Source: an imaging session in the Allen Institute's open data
# Running lifts the inhibitory cells of visual cortex, and drinking quickly lowers them

When this mouse ran, most inhibitory neurons in the upper layers of its primary visual cortex held a high level of activity. When it earned a drop of water, they lost most of that extra activity within two seconds. A similar slowdown without water had about a third of the effect, and even a full stop acted more slowly. Drinking seems to switch off the network's running state faster than the legs alone would predict.

The cells did not come back together. Those that answer pictures, mostly deeper down, recovered within a few seconds. A smaller group near the surface, active in the gaps between pictures, recovered slowly and was still climbing tens of seconds later, as it also did in runs that began without a reward. That slow climb was visible because the mouse was an impatient learner, whose early licks kept postponing the next reward.

## The circuit and the experiment

Cortical inhibitory neurons come in several families. Parvalbumin cells restrain the cell bodies of excitatory neurons, and somatostatin cells restrain their dendrites. VIP cells mainly inhibit other inhibitory cells, and a further set lives in layer 1, among incoming feedback axons. Here all families carried the calcium indicator jGCaMP8s, with nothing to tell them apart. Any family name below is therefore a guess. Excitatory cells were not recorded.

The recording followed 428 cells for an hour in one adult male mouse. They lay in eight planes, each 400 µm wide, from 30 to 318 µm deep: roughly layer 1 to the bottom of layer 2/3. "Activity" means fluorescence as a percentage above each cell's baseline, an indirect measure of firing. Each cell was seen about 11 times a second, so timings may be off by tens of milliseconds.

The mouse stood on a running disc and watched one of eight natural pictures flash for a quarter of a second, with half-second grey gaps. Licking when the picture changed earned 10 µl of water. This is the training stage at which natural pictures replace gratings. The mouse caught 76 of 140 changes (hits) and received six free, half-size rewards. It spoiled 886 of 1,050 trials by licking early, so one picture could repeat up to 198 times.

Its behaviour shifted over the hour. In the first 20 minutes it mostly stood, caught 19 of 21 changes, and also licked at 40% of comparable repeats. In the last 20 minutes it mostly ran, caught 31 of 81, and licked at 10% of repeats.

## 1. Drinking quickly removes the activity that running adds

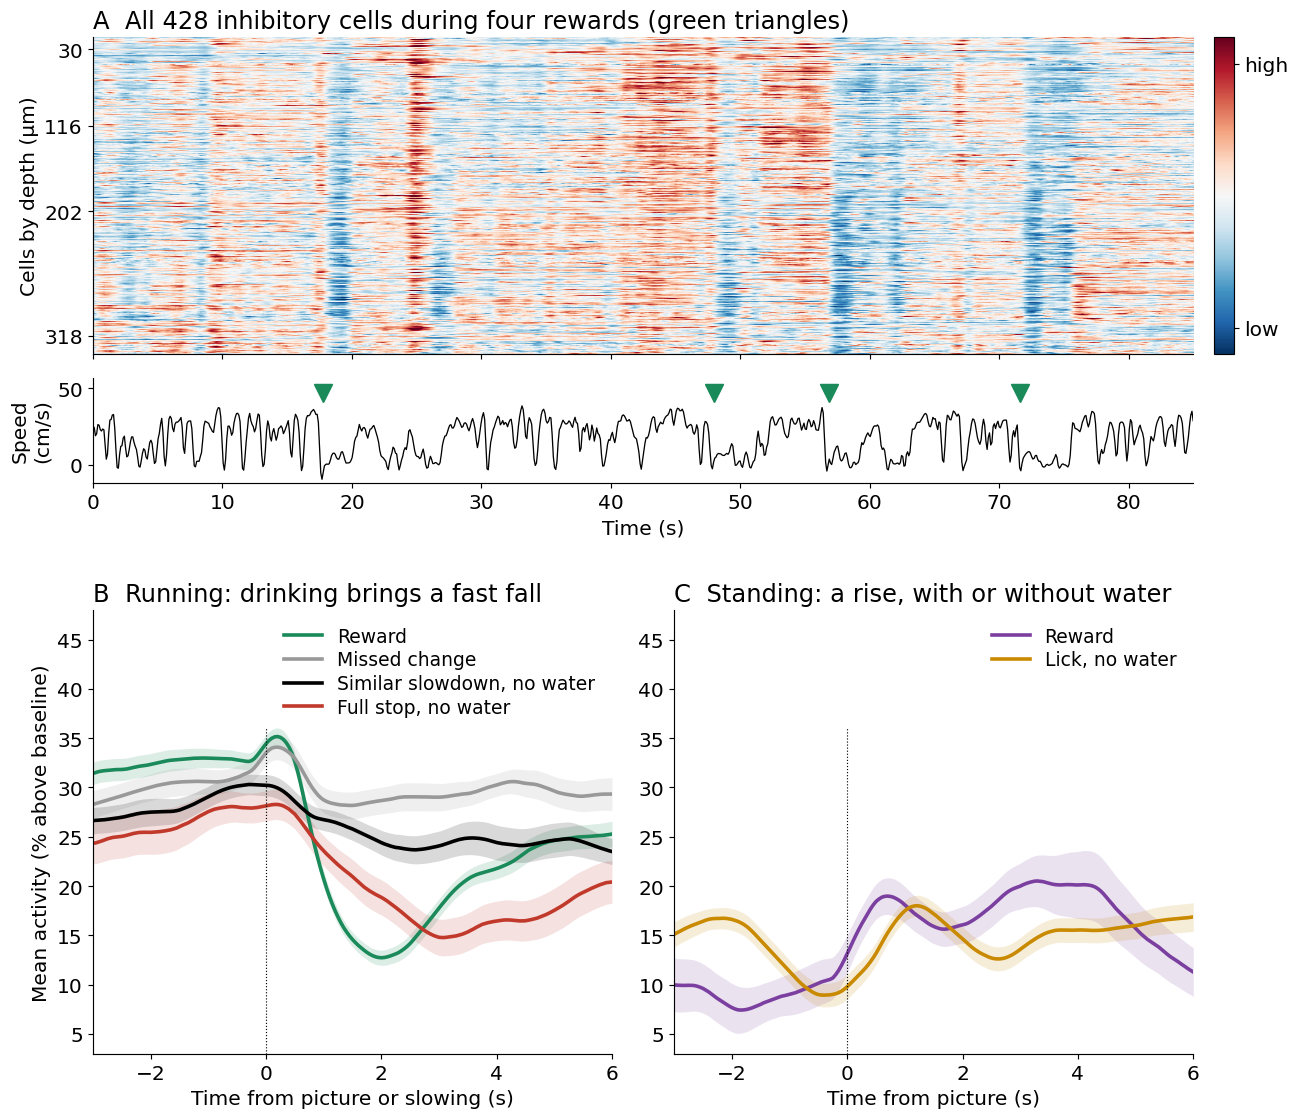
After all 59 rewards earned while running, the population's activity fell. On average it went from 33% before the change to 14% between 1.5 and 3 seconds after it, close to the 11% of a standing mouse. Water arrived at about 0.45 s, the fall was half complete by 0.85 s, and it reached bottom at 2 s. In all, 354 cells (83%) fell reliably and nine rose.

The mouse slows or stops to drink, but wheel speed explains only part of this. Unrewarded slowdowns with a similar speed profile took activity from 30% to 24%. Full stops without water did bring it nearly as low as drinking, from 28% to 15%, but reached bottom a second later. Missed changes took it from 31% to 29%, and unrewarded licks during running hardly moved it. The fall appeared in both raw and background-corrected fluorescence, and in the cells least affected by brain movement.

The 21 rewards given to a standing mouse, mostly early in the hour, were followed by a rise from 10% to 18%. This need not be a response to water. Dry licks while standing raised activity from 10% to 14%, and the remaining difference disappeared after allowing for small movements of the wheel.

Running and standing trials thus ended at similar averages, but not in one common state. Of the two groups described below, picture cells ended lower after running than after standing (10% against 17%), and gap cells higher (28% against 19%). Within each kind of trial, the level after a reward still depended on the level before it (slope about 0.4, against about 0.7 after unrewarded licks).

The cells kept seeing throughout. During drinking their pattern of activity still identified the picture on 97% of flashes, tested on held-out stretches of the session, where guessing gives about one in eight.

The cells that gained most from running lost most during drinking (rank correlation 0.72). The simplest guess is that drinking withdraws the input that running supplies, and does so more promptly than a pause. Other work found that reward activates most VIP cells across the cortex (Szadai and colleagues, 2022). In a running mouse, the loss of running drive could hide such a response. This session cannot separate the water from the act of drinking, which took about 13 licks. Allowing for licking removed a third to a half of the fall that speed left unexplained.

## 2. Two groups take turns, at different depths

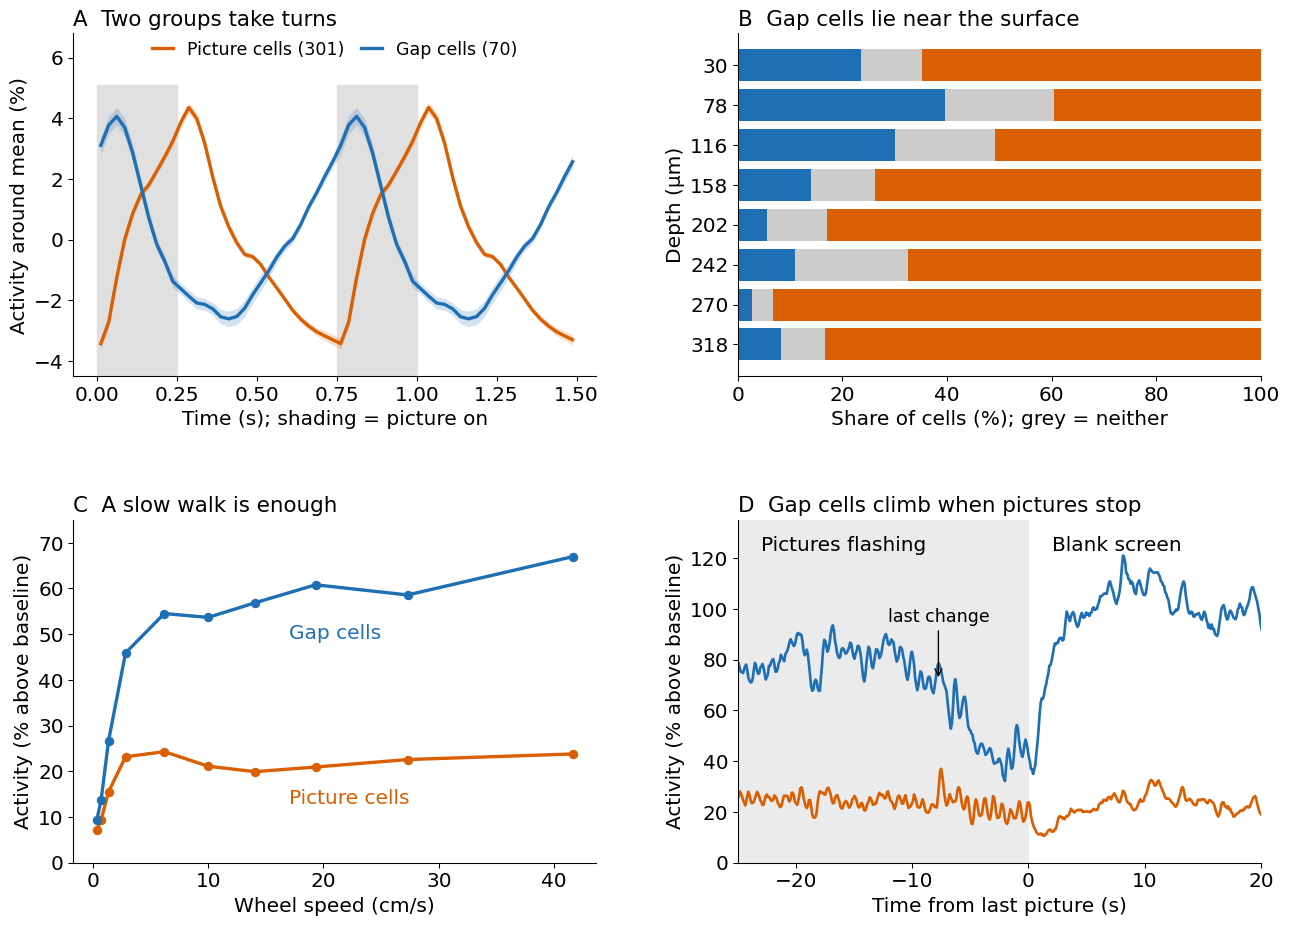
Repeated pictures excited 301 cells (70%), here called picture cells. Their signal typically rose by 5 points and peaked at about 0.29 s, just after the picture vanished. Another 70 cells (16%), the gap cells, climbed through the grey interval, peaked about 0.06 s into the next picture, and then dropped. Cells classified on alternate minutes kept their sign in the other minutes in over 99% of cases. The groups are nonetheless two sides of a continuum, with about 40 to 90 gap cells depending on where the line is drawn.

Gap cells made up 32% of cells at 30 to 116 µm, reaching 40% at 78 µm, but only 6% at 202 µm and below. Their cell bodies were smaller in cross-section, a median 111 µm² against 153 µm², but mostly because cells of both groups were small at 78 to 158 µm. Within a plane the difference was an unreliable 5 ± 6 µm². The top plane, in layer 1, had its own timing. Of its 22 picture cells, 14 peaked within 0.2 s, while the picture was still on. Only 28 of the 184 deep picture cells peaked that early.

The surrounding mesh of inhibitory fibres brightened with each picture, and only 37% of gap cells dipped before that glow was subtracted, so their dip is uncertain. Their climb is more secure: 91% of them brightened late in the gap even in raw fluorescence, while that mesh was mostly dimming. The alternation also held when running speed was steady. It shrank by more than half when the mouse stood without licking, perhaps because there was then little activity to suppress.

Their shallow position and this rhythm suggest that many gap cells are VIP cells. In well-trained mice doing this task, VIP cells ramp between familiar pictures and are suppressed by them, whereas new pictures excite them (Garrett and colleagues, 2020). A similar pattern is present here while the mouse is still in training, though it may have seen these pictures on earlier days. Picture cells are probably a mixture dominated by parvalbumin and somatostatin cells.

Somatostatin and VIP cells are known to inhibit each other, which could produce the alternation. The gap cells' average level depended on which picture was repeating, ranging from 45% to 66%. The pictures that best drove picture cells were not clearly those that held gap cells lowest (correlation −0.14), but eight pictures are too few to confirm or exclude a seesaw between the groups.

## 3. A slow walk switches the network on

Running raised activity in 312 cells (73%) and lowered it in 17. Gap cells went from 14% to 58%, and picture cells from 10% to 21%. Most of the rise came at the very lowest speeds (panel C above). The population averaged 7% with the wheel almost motionless, 28% at just 2 to 4 cm/s, and only 33% above 32 cm/s. Picture cells were flat beyond a slow walk, while gap cells kept a shallow dependence on speed.

In a standing mouse the cells rose and fell together, in swells that partly followed small fidgets of the wheel. With the average effect of each picture removed, the mean correlation between two cells was 0.31. It was nearly the same for cells over 300 µm apart (0.29) as for neighbours. Running cut it to 0.14, though gap cells remained a closer-knit group, at 0.28. On this scale of seconds, gap cells and picture cells moved in the same direction, despite alternating within each flash.

A widely broadcast input that saturates early would explain both the step and the shared swells. Acetylcholine is a candidate, since cholinergic axons in visual cortex signal whether a mouse is moving better than how fast (Yogesh and Keller, 2024). Neither acetylcholine nor pupil size was available here, so movement and arousal cannot be separated.

## 4. With nothing to see, gap cells are more active

When the pictures ended, the mouse kept running in front of a blank screen. Gap cells did not turn around at the moment the next picture was due. They climbed for several more seconds and settled at 103%, against 66% during flashes at a similar speed (panel D above). Of the gap cells, 83% were higher without pictures. Picture cells dipped briefly and then returned to their previous average of 24%. The blank period before the task pointed only weakly the same way, with gap cells at 77% against 69% during slow walking in the next ten minutes.

The climb in each gap therefore need not be a timed prediction of the next picture. It could be the first half-second of a slow recovery from suppression, cut short by every flash. This fits the known preference of VIP cells for weak, low-contrast stimuli (Millman and colleagues, 2020).

Pairs of cells that fluctuated together during the task also tended to do so on the blank screen. The two patterns correlated at 0.29, against less than 0.01 for time-shuffled traces. Some of the network's grouping thus exists without any picture. These blank periods lasted only about 20 seconds each, so they are two observations rather than a repeated test.

## 5. A change doubles the response, whether or not the mouse licks

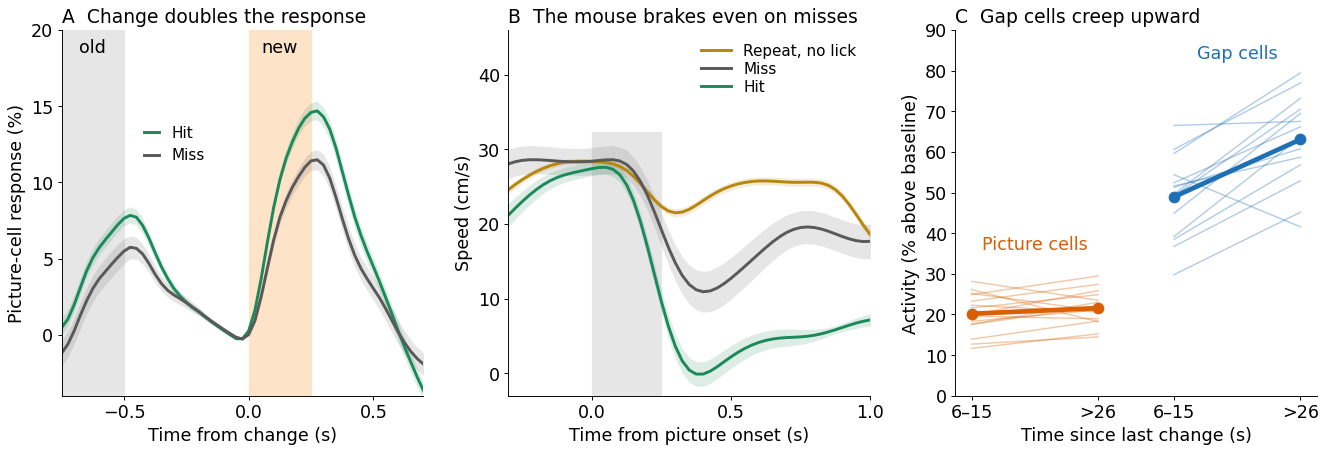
A new picture raised the picture cells' response from 5.3 to 11.2 points, with the eight pictures weighted equally. Across the population, 217 cells responded more to a change and only about a dozen responded less. The extra response was present within about 0.1 s, before the mouse slowed or licked, and it also occurred when the mouse was standing.

It lasted one flash. After missed changes, where no drinking intervened, the first repeat of the new picture was already back at 5 to 6 points. Dozens of further repeats took off only about another tenth. The responses were also specific, with 328 cells (77%) distinguishing among the pictures. Fast adaptation of picture-specific excitatory inputs is the likely cause: a new picture arrives through inputs that have been resting.

Hits drew a somewhat larger response than misses, 12.6 against 10.5. But most misses came late in the hour, and after allowing for time, speed and picture the difference was an unreliable 1 to 2 points.

The mouse's legs suggest that many misses were noticed. When running fast, it cut its speed by more than half on 25 of 40 missed changes, against 22% of comparable repeats without a lick. Even among misses with no late lick, it braked on 12 of 26. Many failures probably arose after visual cortex, in the decision to lick.

## 6. Gap cells recover slowly and keep climbing

After a reward, picture cells were halfway back to their earlier level 3.1 s after the change. Gap cells took about 7.5 s, partly because the mouse was sometimes slow to run again. On the 41 trials where it ran promptly, they took about 5 s. Picture cells had then essentially recovered by 4.5 s (22%, from 23% before), while gap cells were still far down (42%, from 65%). A sluggish indicator is an unlikely cause, because the two groups had fallen equally fast.

The rise went on for much longer. In 16 long stretches of one picture with the mouse running, gap cells averaged 49% at 6 to 15 s after the change, and 63% beyond 26 s. They rose in 15 of the 16 (panel C above). Picture cells stayed nearly level, at 20% and 22%.

Speed and licking did not account for this. Allowing for them, gap cells gained about 6 points with each doubling of elapsed time. Allowing also for how long the mouse had been running left 3.5 ± 0.8 points. The climb was absent when the mouse stood still, and it did not need water. In 45 runs that began at least ten seconds after any reward, gap cells gained 4.4 ± 1.4 points with each doubling of time spent running.

Superficial inhibition therefore carries a trace of the last half-minute or so, and about half of that trace follows how long the mouse has been running. The rest could reflect time since water or time since a new picture, which could not be told apart because 13 of the 16 stretches began with a reward. A slowly accumulating neuromodulator could produce the climb, as could a gradual weakening of the inhibition that gap cells receive. If they are VIP cells, one speculation is that they release excitatory dendrites from inhibition more and more as the run goes on.

## 7. Rare exceptions, and one false group

A few cells broke the rules, and did so in raw fluorescence too. One large cell at 202 µm preferred repetition. Its response shrank from 4.7 to 1.7 points when the picture changed and took a few repeats to return. It may be inhibited by the many cells that a change excites. Another cell at that depth rose from 19% to 30% during drinking, while the network around it fell.

A layer 1 cell averaged only 9% through the task, then held 136% on the final blank screen. No ten-second stretch of the task had exceeded 85%. It stayed quiet on the opening blank screen, when the mouse moved slowly, so it may need both fast running and an empty view. That rests on a single episode.

The most striking apparent group was probably not neural. The running mouse often braked just after a flash, even a repeated one, and 68 cells brightened sharply when it did. However, each cell's braking signal was almost fully predicted by its share in a rapid, common flicker of brightness (correlation 0.92). It was also related to how the cell's brightness changed as the focus drifted over the hour. Both point to the brain shifting through the focal plane. With an estimate of that movement discounted, as it is in the other findings here, only a handful of such cells remained. The session gives no good evidence for a class of inhibitory cells that signals stopping.

## What this adds up to

In this one mouse, upper-layer inhibition carried two kinds of signal. A fast one, strongest in the deeper cells, reported which picture was present and whether it had just changed. A slower one, several times larger in fluorescence and strongest in the superficial gap cells, was switched on by walking, built up over tens of seconds of running, apparently held down by pictures, and cut quickly by drinking. Because some of these cells inhibit other inhibitory cells, their fall during drinking need not mean that excitatory neurons were less inhibited. It does mean that the same picture met a very different inhibitory network two seconds after a reward than half a minute into the next run.

